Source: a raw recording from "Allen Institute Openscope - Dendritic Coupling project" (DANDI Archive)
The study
The authors record two depths of mouse visual cortex at once with a dual-beam two-photon mesoscope, to test whether coupling between apical dendrites and somata depends on how well visual input matches predictions. Mice are habituated to Gabor-patch sequences and natural movies whose patterns are violated in later sessions.

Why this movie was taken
It is one recording of many, an excerpt not chosen for its content, and may be uneventful. An awake, head-fixed female mouse (647715, Rbp4-Cre;Camk2a-tTA;Ai93, 148 days old), free to run on a wheel, views natural movies in their habitual forward direction. Layer 5 pyramidal neurons in the lateromedial visual area express GCaMP6f (brighter when calcium rises). Left: nominal depth 40 µm, aimed at apical dendrites; right: 354 µm, aimed at cell bodies. Bright cells may ghost at the same spot in the other panel. Movies: 'flower' 0.7-9.7 and 10.7-19.7 s, 'Touch of Evil' 20.7-29.7 s, 'worms' 30.7-39.7 s, 'flower' 40.7-49.7 s; blank screen between. Mean running speed is 2-5 cm/s from about 32.5 to 42.5 s, otherwise about 0. Motion-corrected and denoised; 3 raw frames (9.5 Hz) averaged per frame, about 0.3 s apart; fixed contrast set separately per panel, gamma 0.7. Scale not recorded; orientation may be rotated or mirrored.

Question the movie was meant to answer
How does calcium activity in each plane behave over time during familiar movies, blanks and running, and how do the two planes compare?

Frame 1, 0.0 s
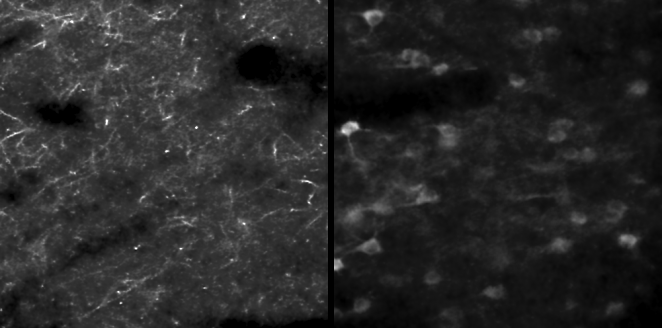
Most of the layer 5 pyramidal neurons look near their resting calcium level as far as one frame can tell, but a few probably have just fired: the animal is still and the screen is blank, 0.7 s before the 'flower' movie. Each cell spans both planes. Its soma and basal dendrites collect much of the feedforward and local input and trigger sodium spikes at the axon, while its apical trunk rises to layer 1 and branches into a tuft that receives much of the feedback from higher areas. From other work, backpropagating spikes can carry calcium up into the tuft, and dendritic calcium spikes can drive somatic bursts. The experiment asks how tightly these compartments couple when visual input is expected, as here.

In the deep plane, GCaMP6f fills the cytoplasm and is dimmer over the nucleus, giving ringed and triangular somata, some with proximal dendrites. A soma just below the large vessel, one cut by the field edge and one far across the field are much brighter than their neighbours, which suggests recent spiking, although more indicator could look the same. In the superficial plane, thin branch segments and bright puncta, probably tuft branches and perhaps spines or branches crossing the plane, lie in a dim neuropil haze. Unlabelled blood vessels probably leave the dark gaps in both planes. No tuft segment can be assigned to a particular soma here.

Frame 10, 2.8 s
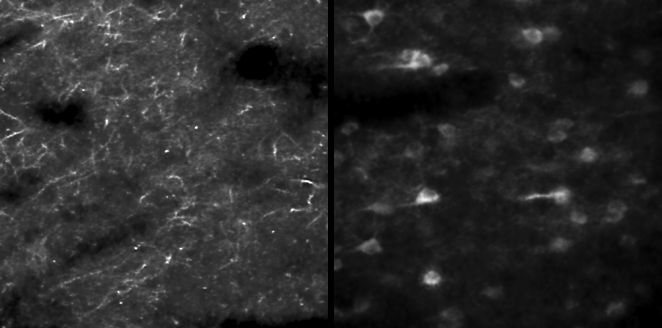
Layer 5 neurons fire sparsely and at staggered times as the 'flower' movie begins, rather than as one synchronous onset response. The cells already bright in the blank, below the large vessel, at the field edge and across the field, keep gaining calcium to 0.3 s and then clear it, so their bursts ended as the movie began; all are near baseline by about 2.5 s. A blurred soma, already brightening around movie onset, peaks near 0.9-1.3 s. By 1.9 s a soma and its attached dendrite have lit up. A triangular soma rises slightly at 1.6 s, flares at 2.5 s and is already dimmer at 2.8 s, while several other cells rise. These fast rises and slower decays suggest brief spike bursts, with calcium then extruded and buffered. One presentation cannot separate movie-driven from spontaneous firing.

The tuft plane produces a clear event at 1.6 s, 0.9 s into the movie. The horizontal limb of a hooked branch flares with segments near it, and so does a pair of branches near the opposite corner; both groups largely fade by 2.2 s. Calcium across separate pieces suggests dendritic spikes or backpropagating bursts, in at least two neurons if the groups are independent. The triangular soma's large burst comes a second later, when the hook is nearly dark, so that burst did not engage this branch strongly.

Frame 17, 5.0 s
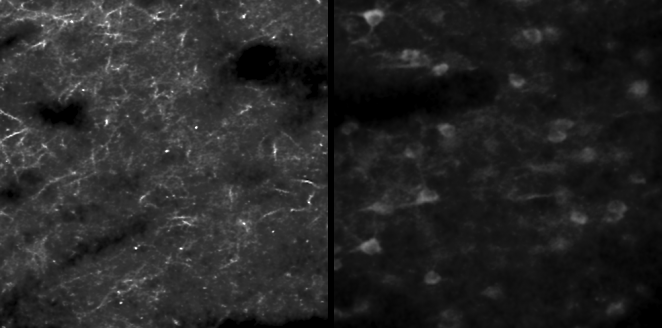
The population's burst of activity peaks at about 3.2 s and then subsides while the 'flower' movie continues, so firing comes in brief, partly overlapping episodes rather than being sustained. The somata above the large vessel and one farther across peak at 3.2 s. A few others, including a blurred, probably out-of-focus cell below the vessel, peak at 3.5 s, and most are near baseline by 4.4-5.0 s.

The tuft plane now shows stronger events than before. Connected branches near one edge flare along their visible length at 3.2 s and largely fade by 3.8 s, as does a separate cluster. Such branch-wide calcium suggests backpropagating bursts or dendritic spikes rather than single-synapse input; thin dendrites probably clear calcium quickly. A faint streak at the matching deep position is probably ghosting, not a soma.

Another tuft branch brightens at 4.1 s and peaks at 4.4 s, with a fainter, distant segment rising beside it, when visible somata are quiet. Joint activity over that distance favours a tuft-wide event over local input to one branch, and its parent soma probably lies outside the imaged plane.

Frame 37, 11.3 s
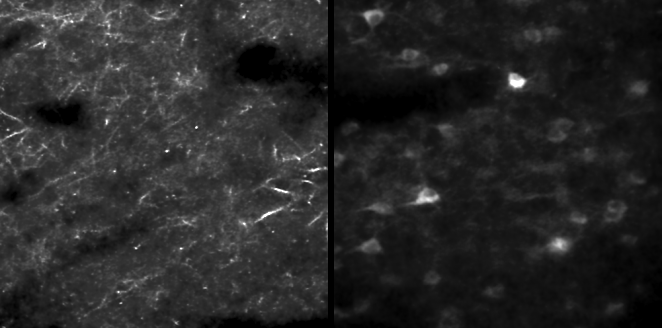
Layer 5 neurons stay sparsely active through the rest of the first 'flower' showing, with one clear tuft event, then a mixed group fires around the start of the second. One soma beside the large vessel is bright at 6.0 s, another far below it at 6.6-6.9 s, the corner soma at 7.6 s and a blurred soma at 7.6-7.9 s. Each is nearly back to baseline within about a second, consistent with brief spike bursts. A different soma lights up at 10.1-10.4 s, during the blank, so not all firing needs a movie on screen; it could be spontaneous or an offset response.

Two somata, one at the end of the vessel and the blurred one, rise within a frame of movie onset and peak at 11.0 s; a triangular soma joins at 11.3 s.

In the tuft plane, widely scattered segments start to rise at 6.0 s, flare together at 6.3 s and fade by 6.9 s. The soma far below the vessel rises just after them, from 6.6 s, so a link is possible but unproven. At 11.3 s several neighbouring branches near one edge flare along their length. Shared network drive or one bursting parent cell could explain them. The faint tuft-plane glow matching the vessel-end soma is probably ghosting.

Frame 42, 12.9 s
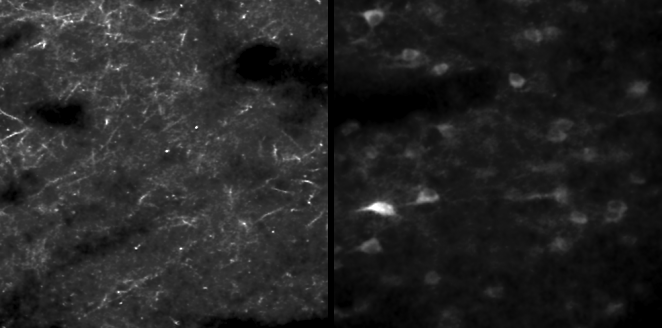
Layer 5 cells that fired early in the first 'flower' showing fire again at nearly the same point of the second, which favours a response to the movie over spontaneous bursting. The hooked tuft branch flares 1.0 s after onset (0.9 s before), and the triangular soma and the soma with the attached process, weaker this time, fire over the next second, as they did then. Responses still vary: the cell at the vessel's end clears most of its calcium by 12.0 s, and it and the blurred cell's burst have no equal match at this point of the first showing. The triangular soma peaks at 11.7 s, dims at 12.0 s, rebrightens at 12.3 s, then decays, so a second spike burst probably arrived before its calcium had cleared. Its close neighbour stays dim until 12.6 s, then flares with its proximal dendrite by 12.9 s: nearby cells need not fire together.

In the tuft plane, the hooked branch's horizontal limb follows a similar double rise at 11.7 and 12.3 s. Backpropagation from the triangular cell could do this, but the two lie far apart, and in the first showing the hook peaked about a second before that cell's main burst, so shared drive is likelier. Branches at another edge flare at 12.0 s and fade by 12.6 s. The neighbour's flare at 12.9 s has no obvious tuft counterpart, perhaps because its tuft lies outside this plane or its spikes did not invade it.

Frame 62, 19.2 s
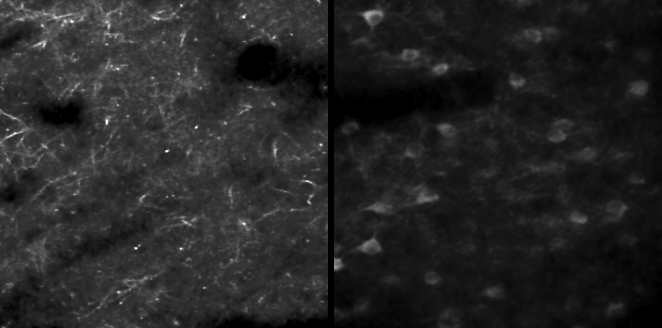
Layer 5 activity thins out through the rest of the second 'flower' showing, with only a few somata firing briefly, one after another. The cell that flared at 12.9 s has lost most of its excess calcium by 13.9 s, probably through buffering and extrusion after a short burst. A soma across from it and another far below are bright at 15.1 s. By 16.1 s the first is at baseline and the second is dimmer, while a blurred, probably out-of-focus cell has lit up. All are near baseline by 17.0 s and quiet at 18.3 s, until a soma at the edge brightens by 19.2 s. The animal is still throughout, so running does not explain these events.

In the tuft plane, a small upper-edge branch flares at 13.2 s, and a compact branching spot at 15.1 s, fading within a step. No equally bright soma sits at the spot's position, so ghosting is unlikely; local dendritic calcium or a burst from an unseen parent cell would fit. At 17.6 s, in the middle of the somatic lull, the same pair of branches that flared at 1.6 s lights up together and fades by 18.3 s. Their repeated pairing suggests one neuron's tuft, and the silence of the visible somata suggests that its soma lies outside the deep plane.

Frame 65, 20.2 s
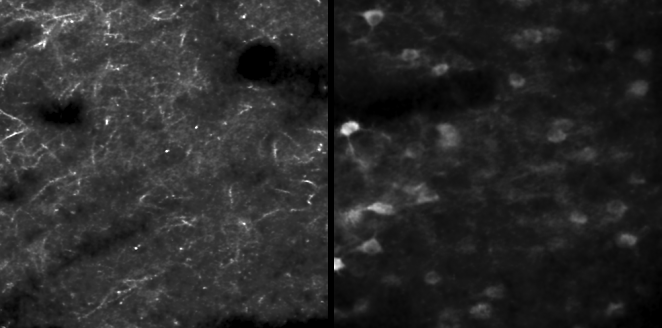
Layer 5 neurons shift from near-quiet to a cluster of staggered bursts as the second 'flower' movie ends and the screen goes blank at 19.7 s. An elongated soma rises by 19.5 s, before offset, peaks at 19.9 s and is already dimming at 20.2 s. The soma just below the large vessel lights up with its proximal dendrites by 20.2 s, along with another cell across the field, while the blurred cell brightens more gradually. The edge soma dims, then rebrightens at 20.2 s, suggesting a second burst. Much the same set was active together in the blank that opened the recording, which favours a recurring ensemble, perhaps released by movie offset; the animal is still, so running does not recruit it.

In the tuft plane, a long branch flares at 19.5-19.9 s and fades by 20.2 s, alongside the elongated soma and laterally close to it. Yet this soma's stronger burst at 12.9 s left the same branch dark. Coupling is therefore only weakly supported; shared drive, or back-propagation that succeeds only sometimes, could explain the difference. The soma below the vessel has no comparably strong tuft counterpart so far.

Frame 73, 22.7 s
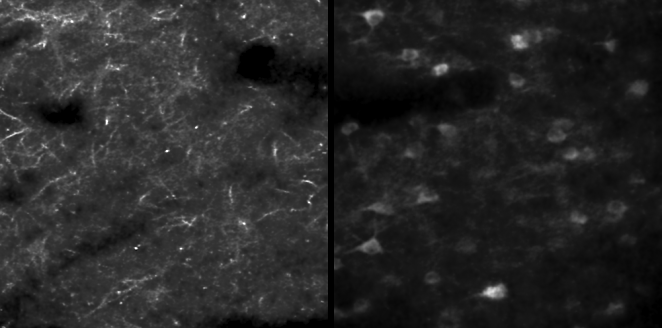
Layer 5 activity passes from the blank-period cells to a different set as 'Touch of Evil' starts at 20.7 s. The soma below the large vessel and the edge soma stay bright through 20.5 s, then lose most of their calcium by 21.1 s. The elongated cell keeps decaying, so no renewed bursting is evident in this group.

A previously dim soma rises by 21.1 s, peaks at 21.4 s and is nearly back to baseline by 22.4 s. Its diffuse profile suggests that the plane grazes the cell. By 22.4 s two more somata are bright, one beyond the vessel and one far below it, and both strengthen by 22.7 s as a soma bordering the vessel joins them. Staggered onsets fit tuning to different scenes better than a shared onset response, but spontaneous bursting remains possible.

Tuft branches mostly hold steady, with only modest brightening near one edge by 22.7 s. Bursts in these somata thus have no clear tuft counterpart here, perhaps because their tufts lie outside the plane.

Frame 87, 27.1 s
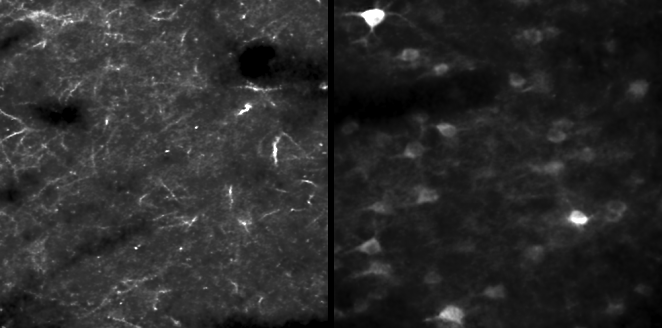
Layer 5 neurons keep handing activity from cell to cell during 'Touch of Evil', and these bursts are stronger than the last few. The soma beyond the vessel is near baseline by 23.3 s. A triangular soma near one edge then flares with its proximal dendrites at 24.3 s and loses most of that calcium by 25.5 s. The soma far below the vessel, dim since 23.3 s, bursts again at 25.5 s. A corner soma fills with calcium along its dendrites by 26.5 s and stays bright at 27.1 s, when two more somata and a blurred cell have also risen. With the animal still, changing scenes or spontaneous bursting could explain this succession.

In the tuft plane, two segments flare at 25.5 s with the lower soma, and several branches near the vessel gap at 27.1 s with the new somatic bursts. Backpropagating bursts or dendritic spikes are plausible, but parentage is unproven. Since those latter branches are still dim at 26.5 s, the corner cell's initial burst did not engage them. The patch at 24.3 s matches the triangular soma's position, so ghosting is likely.

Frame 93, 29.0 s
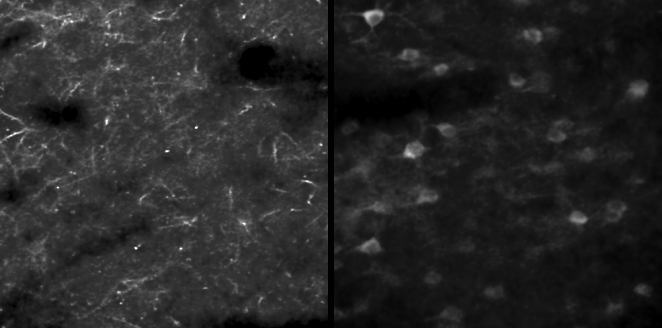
A widespread dendritic event crests in the tuft plane, then somatic firing passes to other layer 5 cells late in 'Touch of Evil'. At 27.4 s, branches beside the vessel gap, the upright limb of the hook, segments reaching the lower edge and the two segments that flared at 25.5 s are bright together. The hook's horizontal limb, so active early in 'flower', stays dark, so the two limbs probably belong to different neurons whose dendrites cross. Such scattered co-activation could come from one neuron's tuft crossing the plane repeatedly, or from several cells under shared drive. Backpropagating bursts or dendritic spikes fit better than single-synapse input. Most of this calcium is gone by 28.0 s, whereas the soma lit at 27.1 s on the far side keeps nearly half of its peak then, as expected if thin dendrites clear calcium faster.

The tuft peaks while the somata lit at 27.1 s are level or fading, which weakens the link I suggested to those cells; an unseen parent is possible. Two other somata flare at 27.7 s, alongside modest brightening of tuft branches near the other vessel gap. A further soma rises at 28.4 s and peaks at 28.7 s with no evident tuft counterpart, so visible somatic and tuft events only partly coincide.

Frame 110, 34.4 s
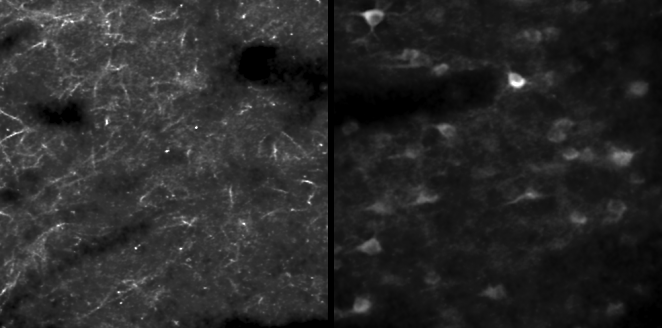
Layer 5 neurons go quiet across the change of movie, then a new group bursts after running begins near 32.5 s. The soma below the vessel clears its calcium by 29.9 s, when one of a closely apposed pair flares during the blank and fades by 30.9 s. No clear somatic burst follows 'worms' onset through 31.5 s. The cell at the vessel's end fires weakly at 32.8 s, and a soma at the lower edge is bright at 33.4 s and dimming by 34.4 s, when the vessel-end cell and another across the field are strongly active. In other work, locomotion raises visually evoked activity of layer 5 somata and tufts alike [PMC6974354], but movie content could equally recruit these cells.

In the tuft plane, branches beside the large vessel gap flare briefly at 33.7 s, and branches at the lower edge jump at 34.0 s; such sudden changes are dendritic calcium. The slower clearing of detail from 32.5 s is different: nearby vessel gaps and deep-cell profiles also change, so running probably shifted the tissue axially; the gradually appearing spindle-shaped cell is ambiguous for the same reason. The diffuse tuft-plane glow near the vessel-end cell's position is probably ghosting.

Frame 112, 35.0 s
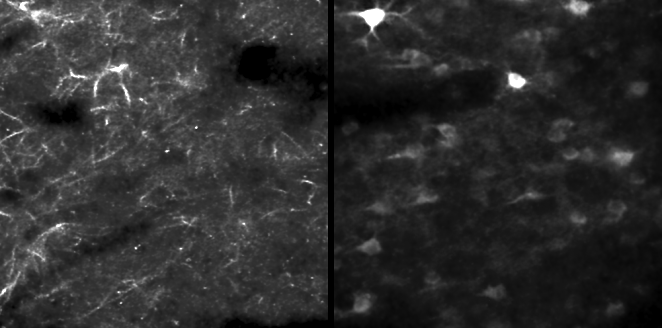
Layer 5 neurons fire more strongly during 'worms' while the animal runs, and the tuft plane produces one of its clearest branch-wide events. By 34.7 s the arching branches near the smaller vessel gap, and several separate segments around them, have flared together, and they stay bright at 35.0 s. Nearby branches barely change, so axial motion is an unlikely cause. Synchronous calcium across these pieces suggests one neuron's tuft crossing the plane repeatedly, engaged by backpropagating bursts or a dendritic spike.

The vessel-end soma, already active at 34.4 s, strengthens in the same step, consistent with another burst. It is a weak candidate parent: it lies well to one side, and its equally strong burst at 11.0 s left these branches dark. Shared drive or an unseen parent fits better.

By 35.0 s the corner soma above the large vessel floods with calcium into its proximal dendrites, and another at the same edge brightens. Tuft-plane branches near the corner and at the opposite lower edge rise then; the soma-shaped patch at the corner cell's position is probably ghosting, beside a genuine curved branch. Running-linked arousal or movie content could drive this.

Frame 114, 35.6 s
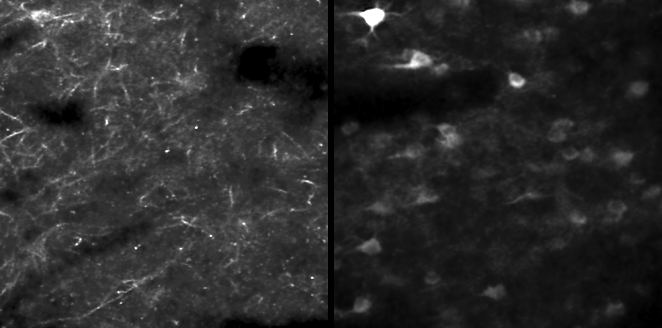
Layer 5 activity passes to another cell while the latest tuft event ends, with 'worms' and running continuing. The arching tuft branches lose most of their calcium by 35.3 s and nearly all by 35.6 s, and the lower-edge branches fade alongside them. The vessel-end soma declines more gradually, and its dimmer nucleus shows again. This lag fits faster clearance from thin dendrites, so it neither proves nor excludes that cell as the parent.

The soma above the large vessel fills with calcium along with its attached process, rising through 35.3 s to 35.6 s, probably from a spike burst. No branch-wide tuft flare accompanies it; only a small looped segment brightens from 35.3 s, which could be local dendritic calcium or a small piece of an active branch.

The corner soma stays saturated while its finer dendrites dim. The tuft-plane patch at its position also persists as neighbouring branches fade, so much of that patch is probably ghosting.

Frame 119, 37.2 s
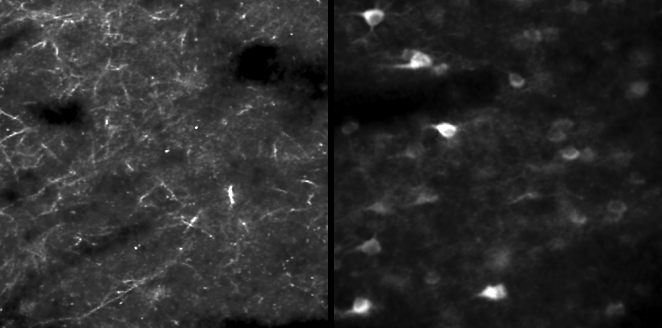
Layer 5 neurons keep bursting in turn as 'worms' and running continue, and tuft calcium rises alongside the newest somatic burst. The soma above the large vessel loses much of its calcium by 36.2 s, then refills with its process to peak at 36.9 s, so a second spike burst probably arrived. A soma far below brightens strongly through 36.6-36.9 s and a lower-edge cell by 37.2 s, while two blurred cells rise and fade earlier. The soma just below the vessel then flares within one step at 37.2 s.

In the tuft plane, the looped segment noted earlier brightens at 36.2 s with an adjoining branch, so it belongs to a longer active branch; the adjoining part fades by 37.2 s while the loop dims more slowly. At 37.2 s, a short upright segment and several scattered ones flare together, in step with the soma below the vessel. The upright segment is poor evidence for that parent, because it also flared at 25.5 and 27.4 s when this soma was near baseline; at 25.5 s it rose with the soma far below. The other scattered segments keep the link plausible, but shared drive is not excluded.

The corner tuft-plane patch fades as the corner soma clears, which supports ghosting.

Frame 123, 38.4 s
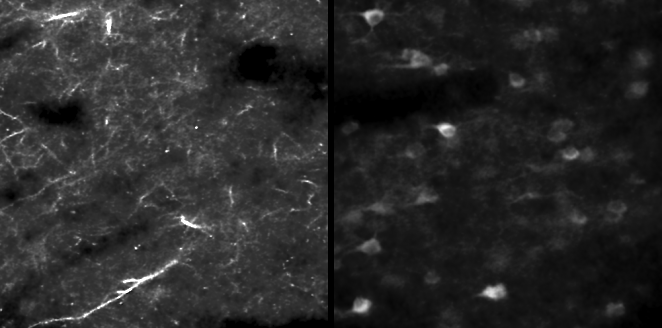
The tuft plane produces another strong branch-wide event while visible layer 5 somata mostly clear calcium, with 'worms' and running continuing. The soma below the vessel peaks at 37.5 s and then decays, while the scattered segments active with it also peak at 37.5 s and mostly dim by 38.1 s. This shared time course keeps the cell a plausible parent of some of them, although the far soma and the lower-edge cell are active too.

At 38.1 s, a long lower-edge dendrite and its side branches flare along their visible length together with a separate segment, and both strengthen by 38.4 s. The segment crosses one that has just faded, so neighbouring dendrites, probably from different neurons, can act independently. The continued rise suggests repeated bursts or a dendritic calcium spike. Two segments near the opposite edge join only at 38.4 s; spread within one tuft would take milliseconds, and the same pair fired together at 1.6 and 17.6 s without the lower dendrite, so it probably belongs to another cell.

No visible soma flares strongly with these branches. Their parent probably lies outside the deep plane, though dendritic spikes without somatic bursting are possible.

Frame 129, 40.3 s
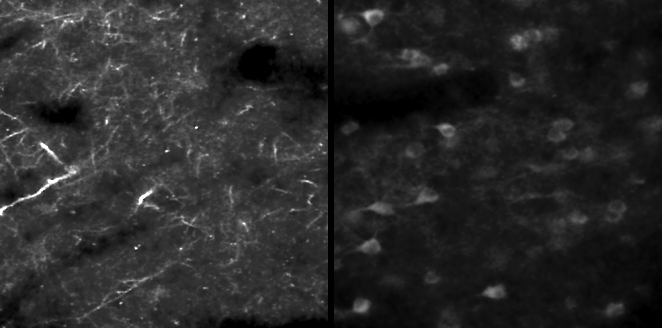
The soma below the vessel bursts again, and some tuft segments that flared with it at 37.2-37.5 s relight too, which supports a link only partly. From 38.8 s a short upright segment, a crossing one and a few scattered ones brighten as the soma refills to a peak at 39.1 s; the branches fade by 39.4 s while the soma clears more slowly. The scattered ones have so far been bright mainly when this soma fired. The upright and crossing pair, however, also lit at 25.5 and 27.4 s without it, so recurring shared drive or an unseen parent explains that pair better.

The long lower-edge dendrite stays bright at 38.8 s and the two opposite-edge segments with it; the edge pair largely clears by 39.1 s and the long dendrite loses more than half, so no sustained plateau follows.

After a tuft lull at 39.4-39.7 s, new branches flare at 40.0 s, soon after 'worms' ends, and strengthen by 40.3 s: connected ones at one edge, and a separate segment. A blurred soma beyond the vessel rises at 40.0 s and one beside the corner cell by 40.3 s, but neither can be assigned as parent. An offset response, continued running or spontaneous bursting could drive this.

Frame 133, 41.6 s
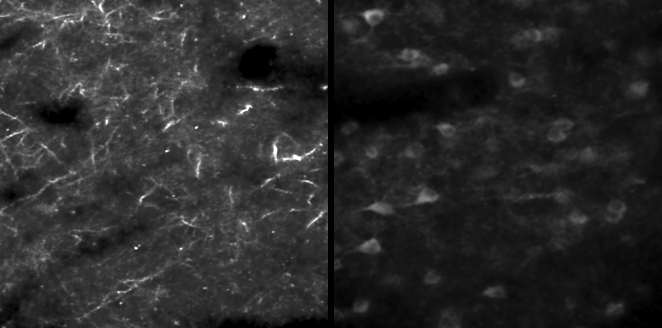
The tuft plane clears one dendritic event and then repeats an earlier one as 'flower' returns at 40.7 s, while most visible layer 5 somata lose calcium. The connected edge branches and the separate segment stay bright but dim together at 40.7 s and are near baseline by 41.0 s. Their matched decay fits one tuft, though shared drive would look alike.

At 41.3 s the upright limb of the hook and a branch below the larger vessel gap brighten. By 41.6 s more branches beside that gap have joined them, and the horizontal limb flares as well, so a bright hook appears. The limbs can act apart: at 27.4 s the upright limb fired with the vessel-gap branches while the horizontal one stayed dark, and early in the first two showings the horizontal limb led. They are probably dendrites of different neurons that cross here. The horizontal limb and its companion segments have now fired about 1 s into 'flower' in all three showings, at 1.6, 11.7 and 41.6 s, and at no comparable strength elsewhere so far. That is good evidence for a response to the movie's content, present with and without running.

The soma below the vessel and the lower-edge cells are dimming, so they are poor candidates for parents. Only a small soma and a faint deep process brighten by 41.6 s.

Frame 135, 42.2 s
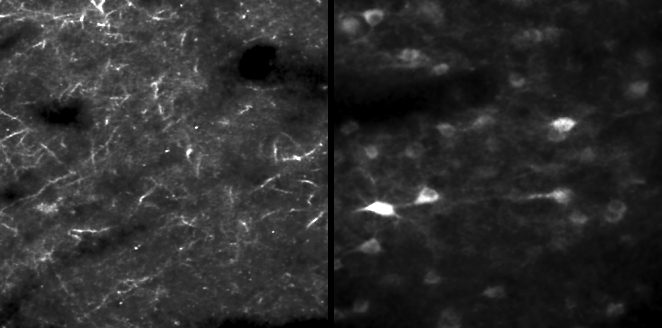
Layer 5 somata now burst in quick succession while the tuft event continues, about 1-1.5 s into the returning 'flower' movie and with running not yet over. The deep process first seen at 41.6 s and its soma fill together by 41.9 s. One cell of an apposed pair brightens through 41.9-42.2 s while its partner stays dim, so touching neighbours fire independently. The strongest burst floods a soma near one edge and its dendrites by 42.2 s; its triangular neighbour rises in the same step, perhaps through shared input. The triangular cell and the process-bearing soma also fired at this point of the first two showings, which favours movie content as the drive; the edge soma's burst is larger than before, and running might add gain.

In the tuft plane, the hook's upright limb dims by 41.9 s, but its horizontal limb stays bright through 42.2 s, probably renewed by a second burst. Many short branches in mid-field flare at 41.9 s, so this is a broad event rather than one branch. Branches at the upper edge, rising from 41.6 s, peak at 41.9 s and persist; a short lower branch flares at 42.2 s with the edge soma. That timing allows a backpropagating burst but does not prove one. The diffuse tuft-plane patch at that soma's position is probably ghosting.

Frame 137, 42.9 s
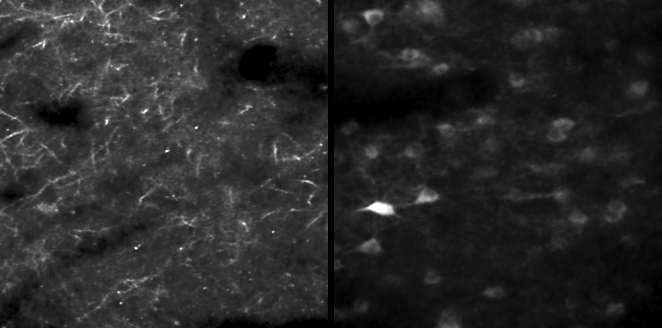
The layer 5 burst group is now clearing its calcium as running ends near 42.5 s, while 'flower' continues. The active cell of the apposed pair drops almost to its ringed baseline by 42.9 s, and the soma with the long process dims along with it, so neither shows signs of renewed bursting. The triangular neighbour of the edge soma holds through 42.5 s and then declines. The edge soma saturates the display at 42.2-42.5 s and is only starting to clear by 42.9 s, which suggests a larger calcium load from a stronger burst. A blurred cell at the upper edge and one at the lower edge brighten by 42.9 s, so activity passes on rather than stopping with the run.

In the tuft plane, upper-edge branches fade first, losing about half by 42.5 s, whereas the short lower branch and the hook's horizontal limb stay bright then and dim by 42.9 s. The hook's prolonged signal, like its double flare in the second showing, suggests repeated bursts. The lower branch's time course fits the triangular neighbour as well as the edge soma, so its parent remains unresolved.

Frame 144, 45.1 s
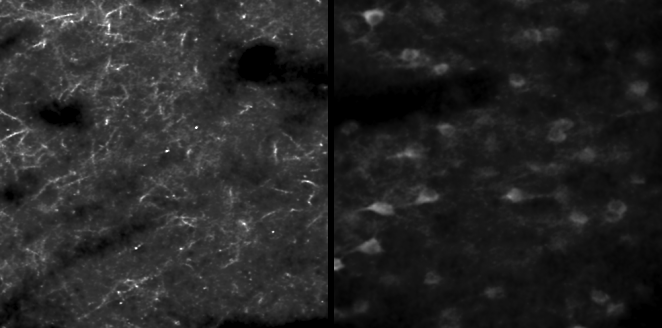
Layer 5 dendrites keep producing branch-wide events after running stops, and none of these can be tied to a visible soma. In the tuft plane, scattered segments between the two larger vessel gaps and further below begin to brighten at 43.2 s, flare together at 43.5 s and are near baseline by 44.1 s. Meanwhile the strongly loaded edge soma is only losing calcium, quickly at first and then slowly, and no other deep cell clearly rises. An unseen parent is likely: in V1 layer 5 neurons, almost all tuft transients also appeared in the soma [PMC6974354].

At 44.4 s an upper-edge branch and a distant lower segment flare together, then both fade by 45.1 s. The same two sites flared at 4.4 s, also 3.7 s into 'flower', so this tuft pattern probably responds to that part of the movie. A soma cut by the field edge rises at 44.1 s, peaks at 44.4 s and declines alongside them, but it was quiet during the 4.4 s event, so it is a poor candidate parent and shared timing is likelier.

Another soma and its dendrites brighten modestly by 44.8 s. By 45.1 s a soma has lit up at the opposite end of the long deep process, so my assignment of that process to the first cell is uncertain.

